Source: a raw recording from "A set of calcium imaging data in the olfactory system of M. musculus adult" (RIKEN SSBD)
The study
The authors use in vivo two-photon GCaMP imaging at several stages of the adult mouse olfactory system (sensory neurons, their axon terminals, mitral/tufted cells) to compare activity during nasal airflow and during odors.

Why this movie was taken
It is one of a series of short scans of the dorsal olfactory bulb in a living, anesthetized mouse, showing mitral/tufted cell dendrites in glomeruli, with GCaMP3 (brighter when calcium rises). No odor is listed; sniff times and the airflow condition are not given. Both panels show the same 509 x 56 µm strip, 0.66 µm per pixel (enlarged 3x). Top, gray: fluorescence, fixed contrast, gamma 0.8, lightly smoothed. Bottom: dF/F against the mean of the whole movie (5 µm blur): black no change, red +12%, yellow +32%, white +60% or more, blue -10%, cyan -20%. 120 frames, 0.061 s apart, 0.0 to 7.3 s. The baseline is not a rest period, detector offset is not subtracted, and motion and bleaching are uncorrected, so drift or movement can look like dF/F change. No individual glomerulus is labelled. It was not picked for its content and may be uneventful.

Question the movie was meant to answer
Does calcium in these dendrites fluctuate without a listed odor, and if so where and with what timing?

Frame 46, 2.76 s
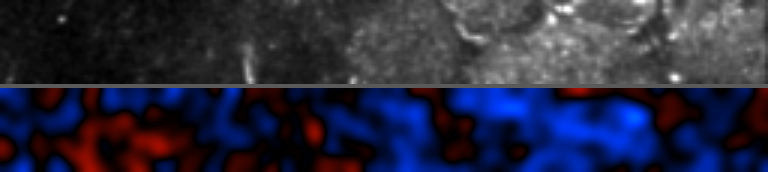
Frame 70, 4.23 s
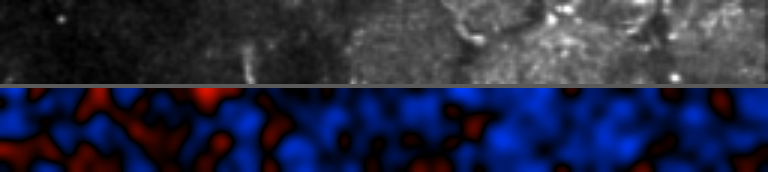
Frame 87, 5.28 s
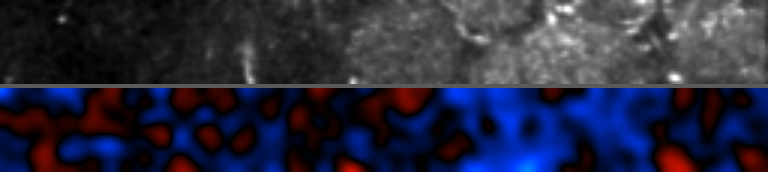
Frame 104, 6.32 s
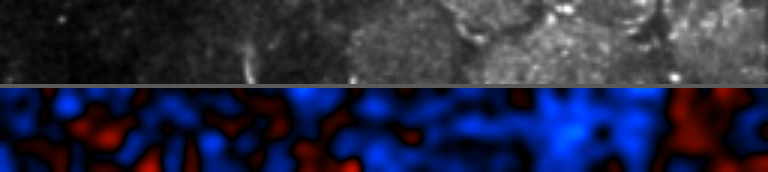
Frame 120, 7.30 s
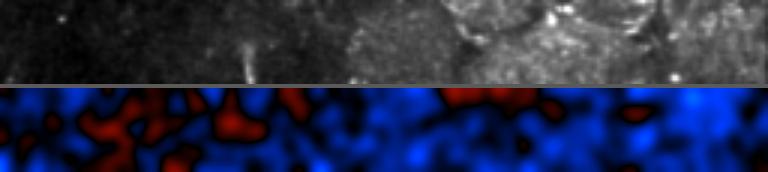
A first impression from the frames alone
The central glomerulus may contain two functional compartments, or two abutting glomeruli, split at a recurring internal border. Seen: the central mass often divides at about the same place, roughly mid-glomerulus. At 4.78 s the far-end-facing half is still above its mean while the other half is below. At 4.97 and 5.40 s the rise is mostly in the far-end-facing half. At 5.58 s the low is deepest in the opposite half, and at 6.32 s it is deepest in the far-end-facing half. Some pulses scored as weak, such as 5.34-5.40 s, may therefore be strong pulses in only part of the tuft field. At 1.41 s both halves rise together, so the border is not absolute. Known: sister cells in one glomerulus usually share input. Inference: this could be two glomeruli not separated in the gray image, a mitral versus tufted tuft layering, or patchy local inhibition. The split runs along the long axis of the strip, so a row-by-row scan delay would not explain it if rows run along that axis.

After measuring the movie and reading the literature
One pulsing glomerulus with slightly uneven halves
In one short recording, a bright central patch of olfactory-bulb dendrites pulses almost as a single unit about 2.8 times per second; in 8 of 20 pulses its two sides differ by a few percent more than noise allows, but it does not behave like two separate glomeruli.

The test that would show a fixed internal border came out against it: a border located in one half of the movie and tested in the other scored -0.008, below the noise limit of +0.021. The tests that would separate two glomeruli directly (odors, axon label, z-stack, a repeat of this field) cannot be run on these files.

Glomeruli usually receive one type of sensory neuron, and the mitral and tufted cells entering one glomerulus largely share its rhythm. The first reader saw the large central glomerulus split at mid-width and asked whether it is really two.

The transient asymmetries are partly real. Of the five frames called asymmetric, four exceed two noise SDs as displayed, but only two (79 and 104) once slow drift and the shared pulse are removed, and frame 104 depends on how the halves are outlined. Frame 24 is symmetric, as reported. Over the movie, 8 of 20 pulses differ between halves beyond noise, where about 1 is expected, in both directions.

Even so, the mass behaves almost as one unit. Its halves correlate at 0.965 after noise correction, against 0.02-0.71 in 4 of 4 comparisons with neighbours. Either half used as a seed lights up the same area, and both pulse at 2.8 Hz within about 6 ms. Injected compartments as different as those neighbours would score about eight times higher than what is seen.

A weak subdivision is not excluded. The residual border score is 0.047 near x=176 against a null 99th percentile of 0.031, even and odd frames agree, and all three thirds of the movie peak at x=176-180. Against it, the best position shifts about 16 µm between movie halves, the residual pattern does not reproduce between them, and a flickering spot supplies part of the score. In other movies a border exceeds its null in only 1 of 5 patches, though general residual structure appears in 4 of 5.

The best reading is one glomerulus with small, patchy differences. That they come from sister cells, and that the rhythm is breathing, is inferred and untested; z-motion is also untested. Baseline choice and drift exaggerate the effect in the reader's window. Diverse inhalation timing among sister tufted cells is in print (PMC6597857), as are distinct microdomains in about 5% of glomeruli (PMC6265328); only a weak, odor-free, mitral/tufted example in a single movie is left. The probable source paper could not be opened.

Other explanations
1. Two abutting glomeruli unseparated in gray: about 3%. Halves are far more alike than 4 of 4 neighbour pairs. Not excluded if both share nearly identical drive; the deciding tests (odor panel, axon label, z-stack) cannot be run here.
2. One glomerulus with two weak discrete zones (mixed sensory input, or mitral versus tufted layering): about 10%. For: thirds and even/odd frames agree. Against: held-out border test fails and PC1 does not reproduce across time halves.
3. Patchy local inhibition: not separable from sister-cell diversity here.
4. Shot noise alone: unlikely, 8 of 20 pulses beyond noise with about 1 expected; it can explain frame 92, and frames 82 and 89 after trend removal.
5. In-plane motion: jitter 0.03 px; correlation with the residual 0.18-0.22, not zero; border stays 0.044 after regressing motion and neighbours. Z-motion untested.
6. Contamination from neighbours: partial correlations -0.16 to 0.06.
7. Slow drift or bleaching against a whole-movie baseline: contributes to the reader's window.
8. Scan delay: halves differ by about 6 ms; not an explanation if rows run along the long axis.

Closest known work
Nearest opened: PMC6265328 (passages). Same - contiguous functional microdomains inside glomeruli of living mice, in about 4.8% of glomeruli in OMP+/- and OMP-GCaMP3 mice, 24.7% in OMP-/-. Differs - sensory axons, odor panels, and domains as distinct as separate glomeruli (separation 0.71 vs 0.63); here the halves are 0.965 correlated. What is left as new is only a weak, odor-free unevenness on the mitral/tufted side, in one movie.
PMC6597857 (passages opened): same - sister superficial tufted cells of one glomerulus differ in inhalation-linked timing. Differs - somata, odor, artificial inhalation, no spatial border.
PMC13116878 (passages opened): same - odor-free activity; elements within one glomerulus are similar, "functional unity". Differs - awake, basal calcium levels.
PMC8059884 (passages opened): inhalation-linked signals on mitral/tufted tufts, averaged per glomerulus.
PMC8270923 (passages opened): correlation maps split one glomerulus into subgroups, but in Xenopus sensory axons with graded odor.
PMC6175855 (passages opened): glomerular neuropil versus cells; no compartments in the passages read.
PMC5890244 (not opened, abstract): sister mitral/tufted cells respond to odors with diverse timing.

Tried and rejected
Seed maps and column correlation matrix: one block, no visible internal border. Residual PC1 across even/odd frames: suggestive only. Residual PC1 and maps across time halves: not reproducible. Held-out border: failed. Dropping a flickering spot (x 172-182, rows >20) lowers the border score from 0.047 to 0.034, so one local feature supplies part of it. Motion and neighbour regressors: no explanation.
Processing: the data are an 8-bit rendering with gamma and smoothing, one optical plane, 7.3 s. Smoothing leaks between interleaved subsets, which inflates reliability and makes the corrected 0.965 a low estimate; it also inflates the left-right subset correlation of 0.41, so I do not rely on that. Surrogates include smoothing, but assume Gaussian noise. The whole-movie baseline of the dF/F panel exaggerates the asymmetry in the reader's window.

